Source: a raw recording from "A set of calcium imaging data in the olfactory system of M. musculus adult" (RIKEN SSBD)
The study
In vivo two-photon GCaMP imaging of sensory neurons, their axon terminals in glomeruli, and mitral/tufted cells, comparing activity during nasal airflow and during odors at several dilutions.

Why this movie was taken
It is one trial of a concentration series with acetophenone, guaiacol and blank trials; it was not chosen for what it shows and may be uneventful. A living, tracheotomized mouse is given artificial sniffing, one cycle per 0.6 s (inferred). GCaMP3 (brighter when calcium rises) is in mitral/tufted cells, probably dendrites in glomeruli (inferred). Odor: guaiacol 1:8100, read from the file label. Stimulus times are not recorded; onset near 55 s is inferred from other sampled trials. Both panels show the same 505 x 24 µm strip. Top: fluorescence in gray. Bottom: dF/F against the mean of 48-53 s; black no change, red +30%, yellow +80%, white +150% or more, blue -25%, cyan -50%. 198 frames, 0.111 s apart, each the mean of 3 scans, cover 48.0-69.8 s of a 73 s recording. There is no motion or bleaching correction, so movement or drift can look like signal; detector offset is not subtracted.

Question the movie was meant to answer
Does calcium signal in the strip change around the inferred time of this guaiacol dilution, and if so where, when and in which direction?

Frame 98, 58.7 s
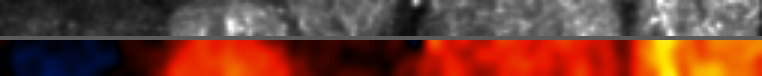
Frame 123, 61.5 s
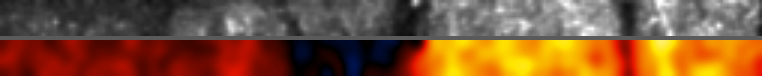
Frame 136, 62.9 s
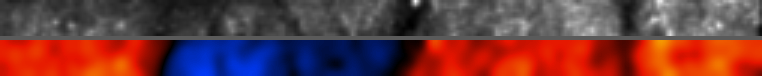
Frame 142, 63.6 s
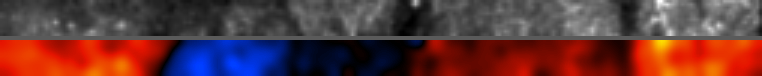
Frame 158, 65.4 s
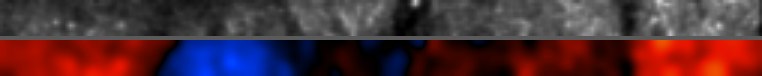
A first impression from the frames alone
Adjacent glomeruli switch in opposite directions near the probable odor offset. Seen: the dim end stays near baseline through the first seconds of odor, rises modestly from about 60 s, then climbs to about 43% near 62.9 s while its neighbour collapses across a sharp border. The largest dim-end response thus comes around or after the inferred offset. The excitation later fades while the neighbour stays low, so simple reciprocal inhibition is not enough. Inference: release from inhibition, a low-affinity receptor reached late, or a receptor response to the airflow change at valve closure could each drive the late rise. Opposite changes in two bordering territories are hard to get from a brightness change.

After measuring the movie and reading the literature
Neighboring smell units swap activity when odor ends
In one trial with a weak guaiacol odor, a patch of nerve endings that had responded little became active at about the time the odor probably ended, while its excited neighbor fell below its resting level; the cause is not known.

The observation holds in this one movie. In the weak guaiacol trial the dim end of the strip, probably one glomerulus, dips slightly at onset, creeps up from about 58 s, then jumps at 61.3-62.4 s to about +100% in display-derived fluorescence (about +29% in roughly decoded dF/F). Its neighbor falls in the same second from +61% to -29% and stays low. The steps are five to nine times the largest baseline step. Image position and local texture are preserved, the border is sharp and the dim end changes evenly. Averaging or excerpting cannot create the step; black-level subtraction exaggerates its size.

The exact opposite switch occurs in 1 of 4 odor trials and not in the blank. It is not a private exchange: 5 of 5 regions step at this time, and in other trials each neighbor changes without the other. The time matches offset changes at the strong doses (61.4-62.1 s), though acetophenone 1:2700 changes later, near 62.4 s, and 36% of the dim end's rise is earlier. Airflow alone is excluded: in the blank both regions move by less than 10%, in the same direction. Stimulus times were never recorded.

The cause is untested. Release from suppression is my leading guess, at about 40%. In 2 of 2 weak-dose trials the dim end loses most of its sniff-locked modulation at onset, and in 2 of 2 strong-dose trials it is strongly excited. But in this movie the modulation is back near baseline from 57.3 s, well before offset; the mean dip is no larger than in the blank; and modulation afterward, relative to brightness, is not above baseline. Slow recruitment by lingering guaiacol, or changes inherited from the sensory input (as PMC8059884 would favor), remain open.

The nearest paper opened, PMC13066794, already reports mitral/tufted glomeruli that fall or rise at odor offset and proposes release of inhibition; its ON-OFF anticorrelation appears here in 1 of 4 trials. The source paper was not available. This is a new case of a known kind.

What might be new is small. The two guaiacol doses, 81-fold apart, give nearly the same pattern just after the odor (r 0.99 over five regions) but not during it (0.35-0.71). Acetophenone does the reverse: its two doses leave opposite patterns (r -0.88). The guaiacol sizes also diverge within seconds, so the match may be a momentary crossing. Repeats, varied pulse length, an odor sensor and sensory-axon imaging would decide.

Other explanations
Lingering guaiacol recruiting G1 slowly, the offset changing the balance. About 35%. For: ramp from about 58 s with recovering sniff modulation; at 1:100 G1, G4 and G5 stay up to the end (+146, +64, +99%); the late-pulse state at 1:100 resembles the post-pulse state at 1:8100 (r 0.89). Against: the step is fast (10-90% in about 1.1 s) and shared by other regions.

Inherited from sensory or glutamate input (receptor-level inhibition, adaptation, rebound). About 20%. For: M/T suppression is nearly always matched by reduced glutamate in PMC8059884. Not testable here.

Airflow step at valve closure as the sole cause. About 2%. The blank gives +9 in G1 and +8 in G2, same sign. It may add a little to the step.

Simple reciprocal inhibition of G1 and G2. Below 3%. In acetophenone 1:2700 G2 is suppressed with G1 near baseline; late in the main movie G1 fades while G2 stays low; at guaiacol 1:100 both fall at offset.

Focus or motion. Below 2%. Sub-pixel shift, kept texture in G1 and G2, absent in the blank.

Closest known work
PMC13066794 (opened; nearest): mouse M/T glomerular dendrites and locust projection neurons have nearly exclusive, anticorrelated, persistent ON and OFF patterns; release of odor-evoked inhibition is proposed for the mouse. Same: M/T glomerular calcium, excited units falling and others rising at offset. Differs: awake, GCaMP6f, fixed concentrations; dose scaling is stated as untested. Here ON and OFF are anticorrelated in 1 of 4 odor trials (r 0.13, 0.87, -0.60, 0.31). Left as new: only one neighbor-pair example and a dose comparison in guaiacol.

PMC3578271 (opened): OFF responses in 3% of juxtaglomerular cells and 2% of glomeruli; delay tracks pulse length. No opposite neighbors reported in the passages read.

PMC11908152 (opened): M/T glomeruli suppressed at low and excited at high concentration, measured during the pulse.

PMC8059884 (opened): slowly recruiting, suppressed and slowly returning glutamate drive, dose dependent; supports the input rival.

PMC6397952 (opened): M/T cells selective for concentration increase or decrease.

Patterson 2013, PMC3761593 (could not be opened; title seen): odor afterimage in the bulb.

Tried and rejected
Brightness, bleaching, motion, focus. A first motion run failed on a function argument and was repeated. Airflow alone (blank). Reciprocal inhibition. General dose independence of post-odor patterns: rejected by acetophenone. Sustained suppression of G1 until offset: not supported, sniff modulation recovers by 57.3 s. My earlier statement that sniff modulation exceeds baseline after the odor is withdrawn: true of raw amplitude, not relative to brightness. General ON-OFF anticorrelation: 1 of 4 trials.

